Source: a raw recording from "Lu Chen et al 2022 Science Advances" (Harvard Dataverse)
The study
Six head-fixed mice were filmed with a miniscope and a behaviour camera while air, heat or von Frey filament stimuli were applied to the face, with whiskers intact or trimmed off. Other mice had fibre photometry. The authors' code scores stimuli, whisking and wiping.

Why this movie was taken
It is one session of that set, not chosen for what it shows: awake C57 mouse c2h6 on a wheel, whiskers intact, 0.4 g von Frey pokes by hand (noxious, under 1 s, every 20-30 s) to the whisker pad. Neurons in layer 2/3 of barrel cortex express synapsin-GCaMP6f (brighter with more calcium). Large left panel: smoothed local dF/F, broad background changes subtracted; black is each pixel's 30th percentile, white +5.2%. Vessel outlines there can come from motion or blood volume. Top right: raw fluorescence, same field, half size. Bottom right: camera view of the mouse; a tool or fingertip may enter. There are 160 frames of 0.2 s (mean of 4 at 20 Hz), 117.0-149.0 s of a 23-min recording. Brain panels are rigidly motion-corrected. Stimulus times and pixel size are unknown; whisk cycles are not resolved; camera sync is approximate, so sub-second lags are unreliable.

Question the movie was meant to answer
Does calcium activity in this barrel cortex field change with facial pokes or the mouse's movements, and if so where and when?

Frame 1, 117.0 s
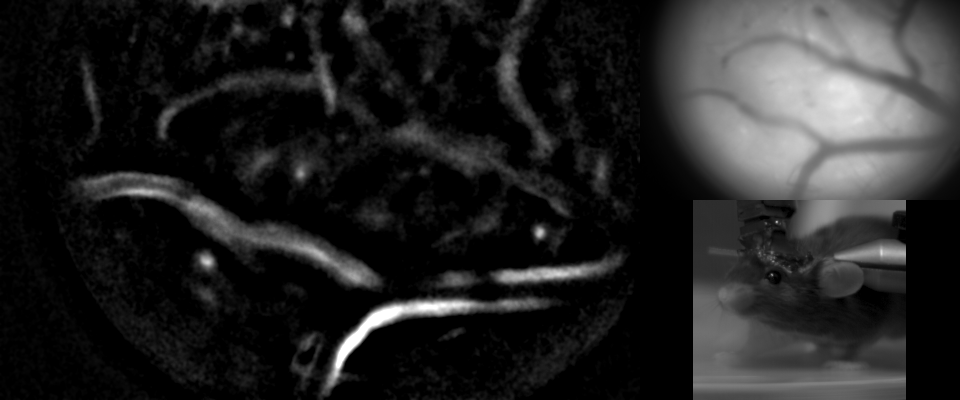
Layer 2/3 neurons in this patch of barrel cortex receive whisker and facial touch signals relayed from trigeminal afferents through brainstem and thalamus, largely via layer 4, and combine them with motor and arousal-related input. In other recordings from awake mice these cells fire sparsely, so even strong touch usually recruits only some of them. Spiking admits calcium, and GCaMP6f reports it as a rise within a fraction of a second and a slower decay. The 0.4 g pokes should engage mechanoreceptors and probably nociceptors in the whisker pad, but they may also provoke whisking, wiping or running, so a response after a poke could be sensory, movement-related or both.

At present the mouse stands head-fixed with its eye open and no filament or hand near its snout, so this looks like a period between pokes. Its paws are slightly blurred, perhaps from stepping, though one frame cannot show that. Only a few compact spots, probably single cell bodies, have raised calcium, one below the long branching vessel and others between the vessels; most of the neuronal field is quiet. The strongest signal follows the surface vessels, and therefore more likely reflects brain displacement or changed blood volume and vessel calibre than neuronal firing.

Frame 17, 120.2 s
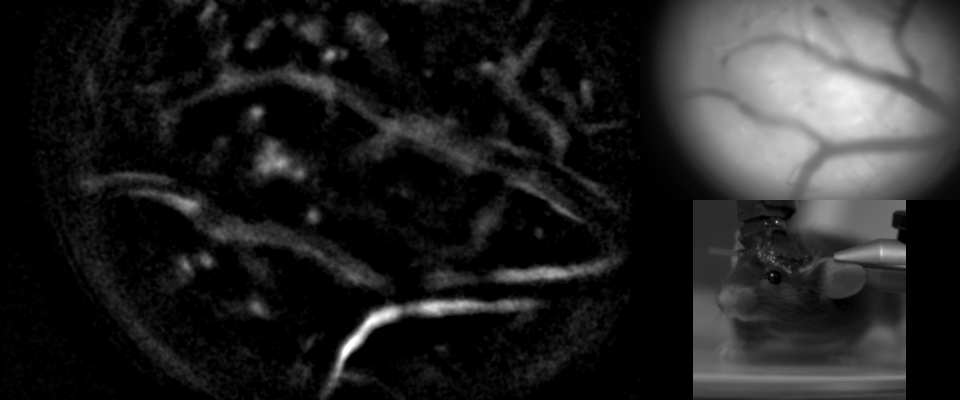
A different small set of layer 2/3 neurons becomes active with no filament visible at the snout, so this turnover probably reflects spontaneous or movement-related input rather than a poke. Between the two long vessels, a clustered patch gains calcium from about 118.6 s and is clearly raised by 119.6 s, with a compact spot just above it. Another compact spot above the lower vessel, probably one cell body, appears at about 119.2 s and is already dimming. Meanwhile the bright cell below that vessel, strong until about 118 s, fades over roughly two seconds, as expected when firing slows and GCaMP6f signal decays. The patch may combine several cell bodies with surrounding neuropil.

The mouse's paws blur and change place, supporting the earlier suggestion of stepping, and by 120.2 s its body is more drawn in. Raw fluorescence rises about 3% over the whole field between 118.2 and 119.2 s, which could be shared calcium during stepping or a fall in blood volume. The patch brightens before the posture change, so the change cannot have started it; stepping might have. The upper vessel outlines rearrange at the same time, and small brain displacement explains only part of that.

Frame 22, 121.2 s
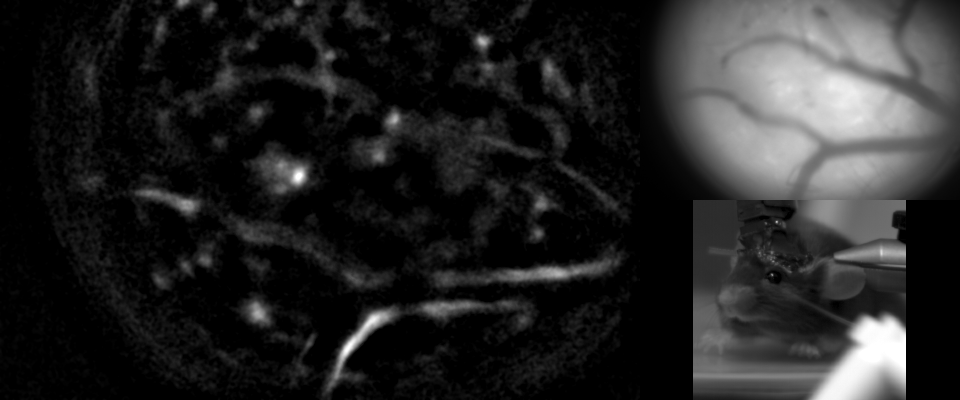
Several layer 2/3 neurons raise their calcium as the filament approaches, but the response starts too early to credit to a poke. At the edge of the clustered patch, one compact spot, probably a cell body, strengthens from about 120.4 s and is the patch's brightest point by 121.2 s, supporting a mixture of cells and neuropil. Farther below the lower vessel, a second site has been climbing since about 119.6 s, before the hand came into view; the cell nearer that vessel, bright at the start, keeps fading. Two spots beside the middle of the upper vessel also emerge, and another near the upper right branch follows by about 121.0-121.2 s.

The mouse shifts its paws and arches its back by 120.6 s; the hand appears at 120.8 s, and the filament lies across the cheek by 121.0-121.2 s, with contact unclear. Raw fluorescence has not yet risen across the field, so only scattered cells are engaged. Movement or arousal could drive the early rises, while touch might add to later ones, though camera timing cannot separate them. The upper vessel outline fades as posture changes, from a mixture of altered blood volume and slight displacement.

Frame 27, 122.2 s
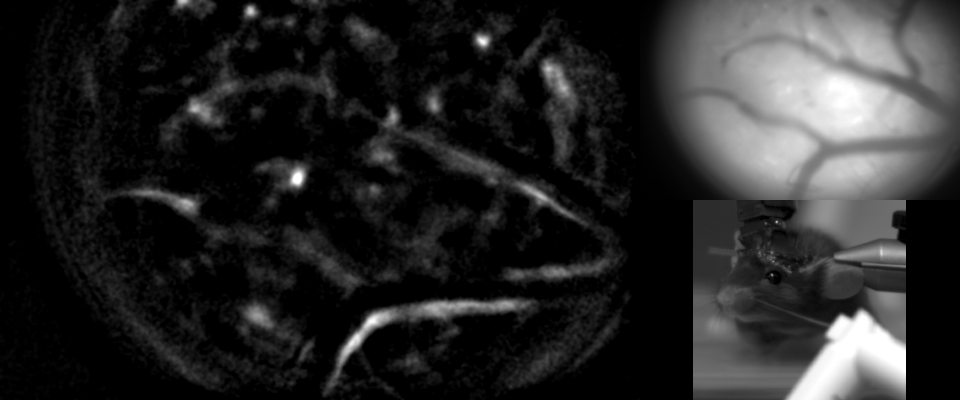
A regional calcium response now spreads through layer 2/3 as the filament reaches the whiskers, before any sign of a poke. From about 121.6 s raw fluorescence climbs, most steeply between the converging trunks of the two long vessels (about 8% by 122.2 s) and in the tissue on both sides of the lower vessel's descending branch, while the tissue around the vessels' thin ends gains only about 2%. So uneven a rise, within 0.6 s, is hard to explain by focus or blood volume alone and fits many cells and their neuropil answering together; in other awake mice, whisker touch drives waves of activity within and across barrels (PMC11784861). Background subtraction hides this shared rise and leaves individual cells: the compact spot beside the patch stays bright as its surround fades, the spot near the upper right branch persists, and small spots emerge at the upper edge and near the left end of the upper vessel.

The filament tip lies at the rear of the whisker pad from 121.6 s, so it is probably pushing against whiskers, although single whiskers are not resolved there. The eye stays open and the filament straight, so skin contact is unproven. The mouse also lowers and rounds its back, leaving movement as a second candidate.

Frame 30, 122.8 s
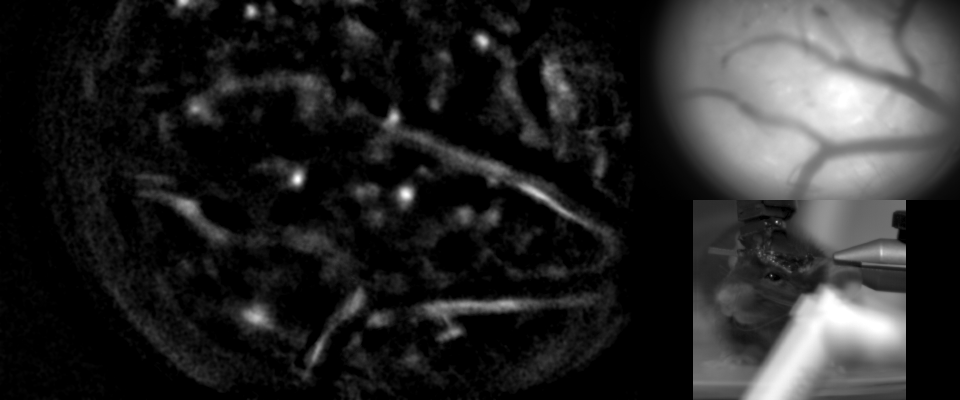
The poke probably lands now: the mouse reacts defensively while a few more layer 2/3 neurons join a regional response that was already at its height. By 122.6 s the filament bows and the eye narrows, and both persist at 122.8 s as the hand pushes closer. Bowing suggests that force is reaching the face. The squint is probably a trigeminal-facial protective reflex through the brainstem, which does not require barrel cortex.

Between the two long vessels, a compact spot, probably one cell body, is faint at 122.4 s, bright by 122.6 s and sustained at 122.8 s, with weaker neighbours beside it. The spot by the earlier patch dims slightly, so active cells are changing rather than all rising together. Raw fluorescence peaked near 122.2 s and does not climb further when the filament bows. The extra force therefore adds no visible field-wide calcium beyond what followed the filament's arrival at the whiskers. Whisker-pad input could recruit the new group, but the body also shifts and rounds, leaving movement and arousal possible. The lower vessel outline breaks and rearranges, which brain displacement explains well here.

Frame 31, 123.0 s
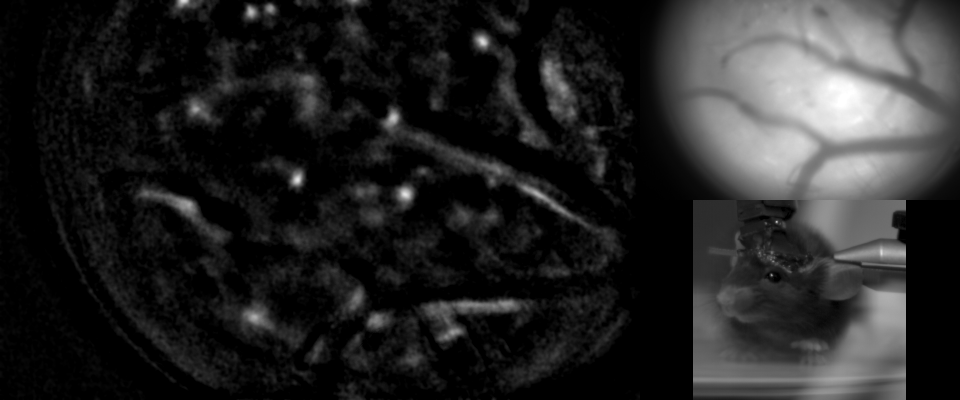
The poke has ended, but the neurons it may have recruited still have raised calcium. By 123.0 s the filament is off the face and only a blur of the leaving hand remains; the mouse's eye is reopening though not yet as wide as before, so the squint eased as the stimulus was withdrawn. That supports a brief protective reflex, though the looming hand could also have contributed to it.

The compact spot between the two long vessels, its neighbour toward the middle of the field and the one near the upper right branch all stay bright. Raw fluorescence between the converging trunks is also still about 7% above its level before the approach. GCaMP6f decays over hundreds of milliseconds, so this persistence need not mean continued firing. A second spot now stands beside the one at the upper edge, and another strengthens at the lower vessel's fork. The first is probably a newly active cell; the second lies against a shifting vessel edge and is less certain.

The mouse sits hunched with a forepaw down and is not visibly wiping its face. The lower vessel's branch outline starts to darken, which displacement hardly explains, so blood volume has probably begun to rise.

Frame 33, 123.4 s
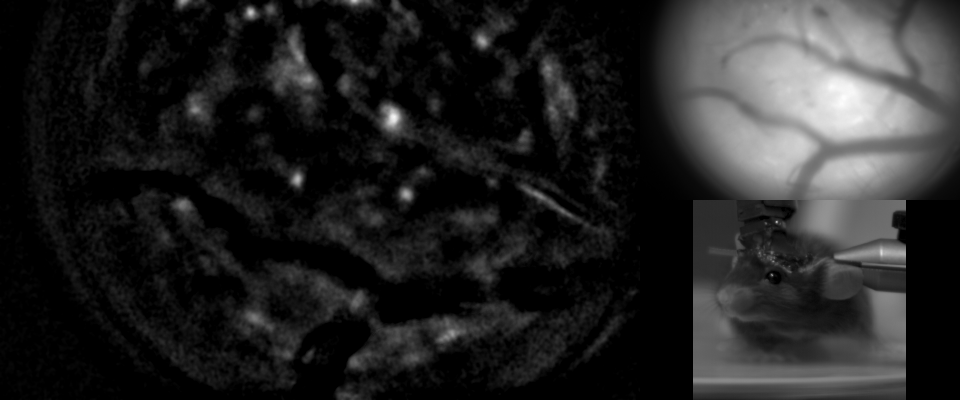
The poke-period neurons are beginning to quiet while the mouse moves, and one site stays strong after the filament has gone. Beside the middle of the upper vessel, a compact spot, probably one cell body or a few close together, grows brighter and broader through 123.2-123.4 s. The spot near the upper right branch and the pair between the long vessels dim, as GCaMP6f signal should when firing slows. Tissue along a small vessel above the upper vessel's arch also brightens, but there displacement could produce it.

The mouse's paws blur and its hindquarters shift with its eye open, probably stepping, and no wipe is visible. This late rise therefore fits movement or arousal better than direct touch, although lingering sensory activity remains possible.

The regional response is now collapsing: between 123.2 and 123.4 s raw fluorescence drops by about 3% over the field, and between the converging trunks its gain roughly halves. The lower vessel darkens along nearly its whole course during this drop. Calcium is therefore not rising in the surrounding neuropil, and the brighter flanks are only relative. Vessel dilation or increased blood volume, with some displacement, is the better reading.

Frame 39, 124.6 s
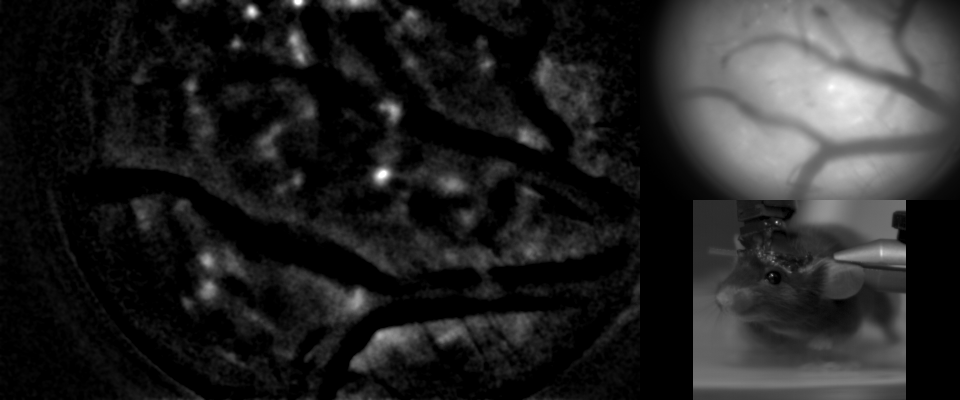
Layer 2/3 activity passes to new cells well after the poke, as the mouse walks. The pair of poke-period spots between the long vessels fades over about a second, and the site beside the upper vessel dims until about 124.0 s, then lingers as a small arc, probably neighbouring cells or processes. Between them a compact spot, probably one cell body, appears at about 123.8 s and climbs steadily to 124.6 s, suggesting repeated firing rather than one brief burst. Two cells at the upper edge also become strong. Below the lower vessel, the cell that was bright at the start brightens again by 124.2 s and another beside it by 124.6 s.

The mouse's paws blur and its body lengthens, with no filament or wipe visible, so locomotion, whisking or arousal probably drives these late cells, though delayed poke effects remain possible.

Raw fluorescence has fallen about 9% across the field since 123.2 s. Both vessel trees darken along their length, and the lower trunk looks about a tenth wider than at the squint. Wider, darker vessels over dimming tissue favour increased blood volume, because haemoglobin absorbs GCaMP light (PMC5003860), together with calcium clearing from the regional response. Some displacement is also present.

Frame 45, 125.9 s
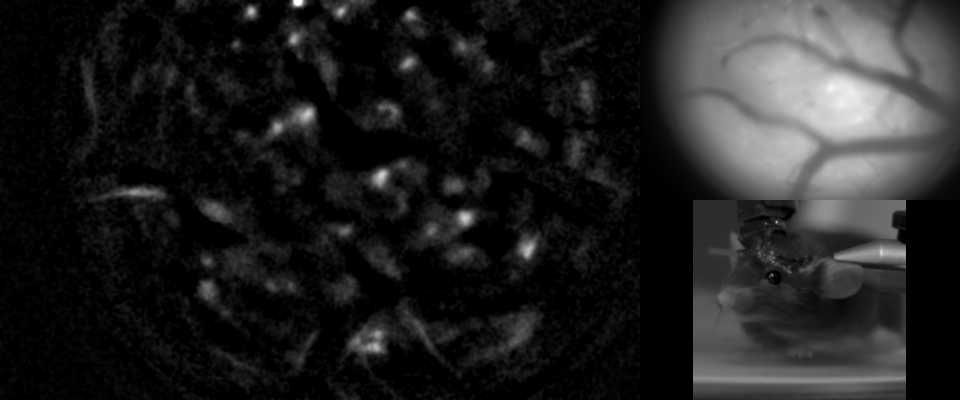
Layer 2/3 activity keeps passing between cells about three seconds after the poke, while the mouse walks and then gathers its body. The cell between the long vessels that climbed earlier stays bright until about 125.3 s, then dims, as expected when firing slows. A neighbour toward the lower vessel takes over, strengthening from 124.8 s to a plateau by 125.5 s, and another site farther along that vessel rises through 125.9 s. A row of cells just beneath the upper vessel's arch gains calcium from about 125.1 s, and a cell at the upper edge, bright since about 124 s, holds its signal. These staggered rises, with no filament or wipe visible, fit locomotion, whisking or ongoing cortical activity better than one delayed poke response. The grainy cluster by the lower vessel's fork is less certain because it borders a changing vessel edge.

The dark vessel outlines break up mainly after 125.3 s, as the posture changes. Raw fluorescence stays nearly level meanwhile, so falling neuropil calcium is not needed. Displacement explains part of the change, and the lower trunk also narrows again, so blood volume is probably recovering.

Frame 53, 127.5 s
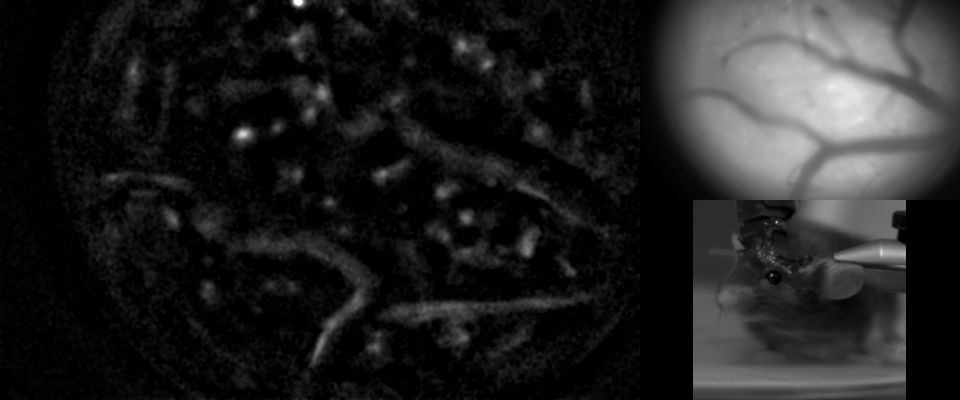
The neurons active during the walk are quieting about four to five seconds after the poke, while a few others come on. Between the long vessels, the cell that climbed earlier and the neighbour that took over both dim gradually through 127.5 s, as expected when firing slows and calcium is cleared, and the site farther along the lower vessel stays up longer. A compact spot at the outer end of the row beneath the upper vessel's arch, probably one cell body, emerges by 126.5 s and is clearly raised by 127.3-127.5 s as the rest of the row fades. A cell at the upper edge is at its brightest, after more than three seconds of raised calcium that suggest repeated firing. The mouse arches, stretches and gathers itself again with paws blurred, and no filament or clear wipe is visible, so ongoing cortical activity or movement fits these rises better than touch.

The lower vessel brightens first along one flank, favouring displacement, but by 127.5 s much of both vessel courses is bright, and reduced blood volume could add to this. The fork cluster merges into that edge by 126.5 s, making a neuronal origin less likely.

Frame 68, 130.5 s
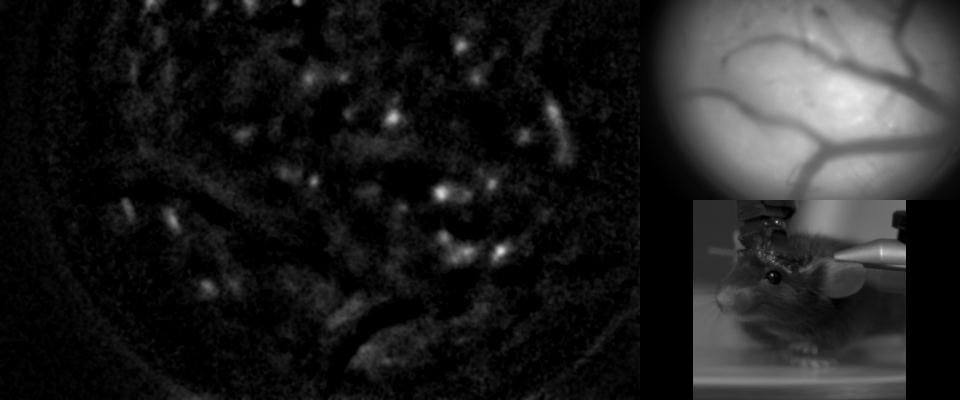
Neighbouring layer 2/3 neurons become active together six to eight seconds after the poke, with no filament visible. Between the long vessels, one compact spot, probably a cell body, is clear at 128.5 s. By 129.1 s others surround it, and the strongest peaks around 129.5-129.9 s. A cell nearer the lower vessel's trunk climbs until about 130 s and stays bright at 130.5 s. Signal lasting over a second suggests repeated firing, perhaps from shared local input. Three spots below the lower vessel's thin end instead peak near 128.5-129.5 s and then fade, while one beside the upper vessel rises only by 129.9-130.5 s, so the cells are not rising in unison.

The mouse keeps shifting and stretching until about 129.9 s, then shows sharper paws by 130.5 s, perhaps pausing. Movement, whisking or arousal could drive these cells, but their differing times fit no single movement. The vessel edges vanish by 128.5 s and return by 129.1 s as the lower trunk narrows slightly and raw fluorescence rises about 3% over the whole field; both then reverse. That even, paired change fits a swing in blood volume, perhaps with depth, better than sideways displacement, and unlike the response to the filament's arrival it builds no strong regional patch.

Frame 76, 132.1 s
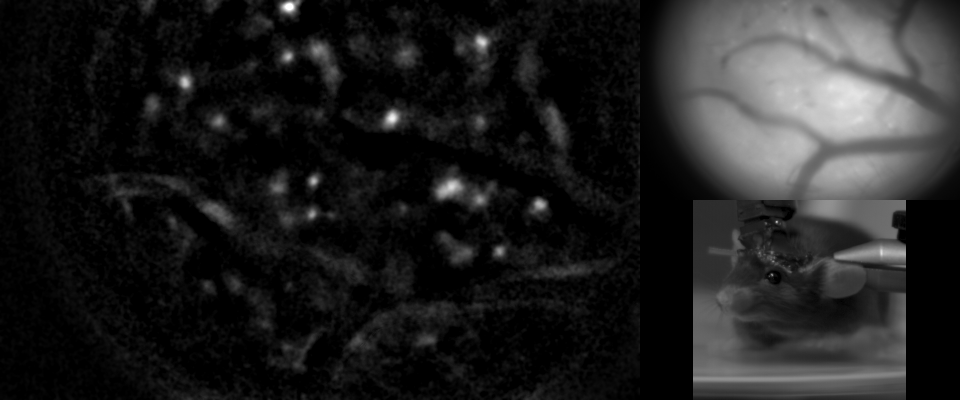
Layer 2/3 activity spreads to more scattered cells about eight to nine seconds after the poke, as the mouse's brief pause ends. With no filament visible, its body blurs at 130.7 s; it then arches, stretches and gathers itself again.

Several sites rise by 131.1 s: the cell beside the upper vessel, a compact spot near that vessel's left end, and two between the long vessels. One of those two peaks around 131.1-131.3 s and dims, while its close neighbour emerges only by 131.5 s. Cells at the upper edge and near the upper right branch brighten later, by 131.9-132.1 s, as the cell nearer the lower vessel fades. Renewed movement, whisking or arousal may recruit some of them, but the staggered timing also fits ongoing cortical activity.

The upper vessel darkens while the lower one changes from dark to bright-edged. Uniform dilation would not explain those opposite changes, so brain displacement probably contributes.

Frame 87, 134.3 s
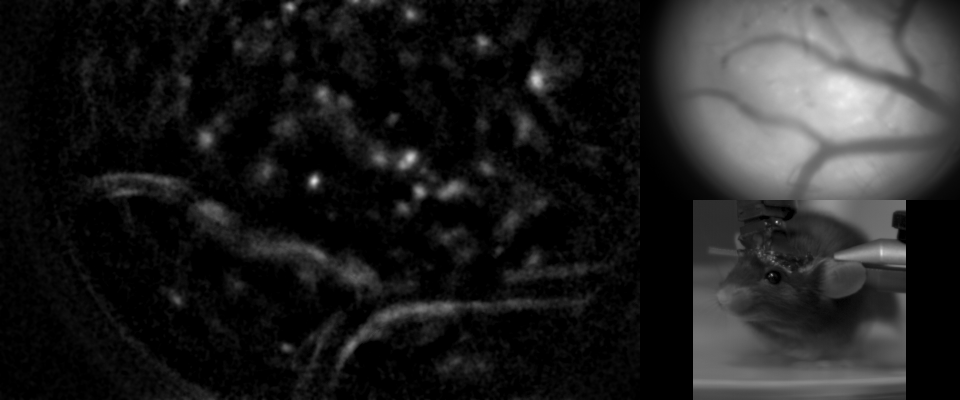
Between the long vessels, layer 2/3 activity keeps passing among close neighbours about nine to eleven seconds after the poke, with no filament visible. One site there rises from 132.5 s, peaks around 132.9-133.1 s and fades. As it declines, a compact spot nearer the upper vessel, probably a cell body, emerges by 133.5 s and is brightest near 134 s; another appears between them by 134.3 s. A longer-lasting bright site beside them dims more slowly. Shared local input or recurrent connections could link these cells, but the sequence alone cannot show that one drives the next.

Cells recruited earlier beside the upper vessel, near its left end and at the upper edge fade. One nearer the lower vessel dims until about 132.9 s, then brightens again by 133.5 s, suggesting renewed firing. A spot along the upper right branch also strengthens, though its vessel edge makes it less certain.

The mouse stretches, gathers and ends hunched, so movement or arousal may contribute. The lower vessel's edges fade and return within two seconds; they fade with almost no sideways displacement, so a small swing in blood volume or depth is likelier.

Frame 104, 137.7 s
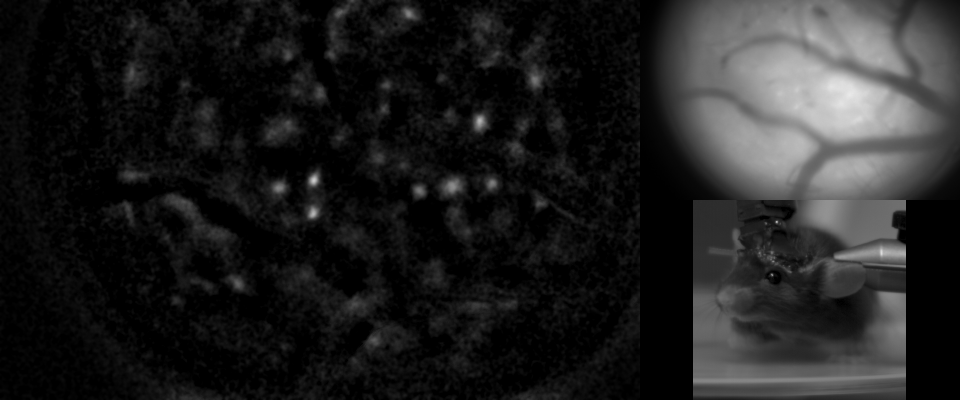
Some layer 2/3 neurons now hold raised calcium for seconds while their neighbours turn over, about 12 to 15 seconds after the poke, with no filament visible. Between the long vessels, the cell nearer the lower vessel stays bright throughout, longer than one brief GCaMP6f transient should last, so it is probably firing repeatedly. Farther along, a compact spot brightens by 134.9 s, holds until about 135.9 s and then dims, as a neighbouring pair fades. A short chain of spots around the upper vessel is clearest at 135.5-135.9 s, then weakens. Beside the persistent cell, one neighbour emerges by 136.5 s and another by 137.1 s, strengthening through 137.7 s.

The mouse stretches around 136.5-137.1 s and is gathered by 137.7 s, so movement may recruit the late cells, though the persistent one spans several postures. Most bright vessel edges disappear with that final gathering, fitting displacement, although the lower vessel's darkened left end could also reflect dilation.

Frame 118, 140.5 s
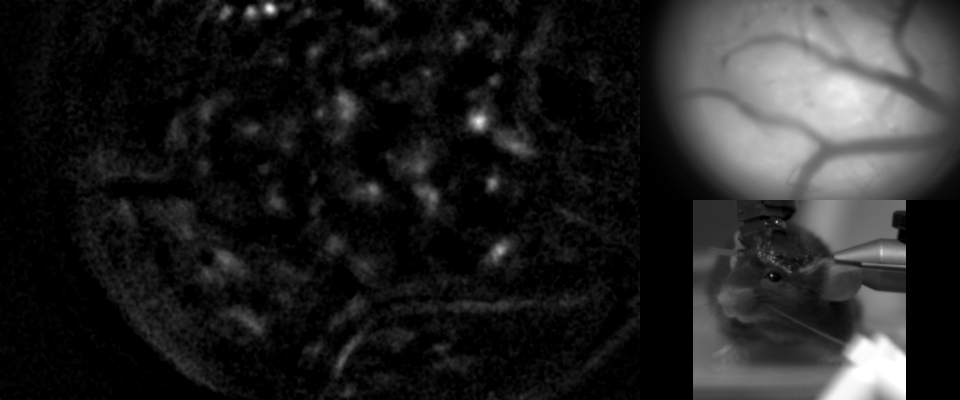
A second regional calcium response begins as the filament comes among the whiskers, again before any clear poke. In the tissue below the lower vessel's thin end, raw fluorescence is about 3% up at 139.9 s, 7% at 140.3 s and 10% at 140.5 s, while most of the field gains a few per cent or less. Many cells and their neuropil probably rise together there, away from the trunk tissue that led during the first approach, perhaps because the filament now meets different whiskers. The filament is first visible at 138.5 s, well short of the pad, and by 140.1-140.5 s its tip passes the lower cheek close to it, so whisker contact is likely though not resolved.

Single cells had already been turning over. Near the upper right branch, one bright since before 138 s peaks around 139 s and stays up to 140.5 s, while a spot above it peaks around 138.7-139.1 s and fades, as do two sites along the upper vessel's lower flank. These early rises fit movement, arousal, perhaps anticipation, or ongoing activity. The persistent cell and its neighbours dim. By 140.5 s a cell above the lower vessel's trunk and a row at the upper edge gain calcium.

The eye narrows from 140.3 s as in the earlier poke, but without clear bowing, and the mouse gathers its body, so skin contact remains unproven.

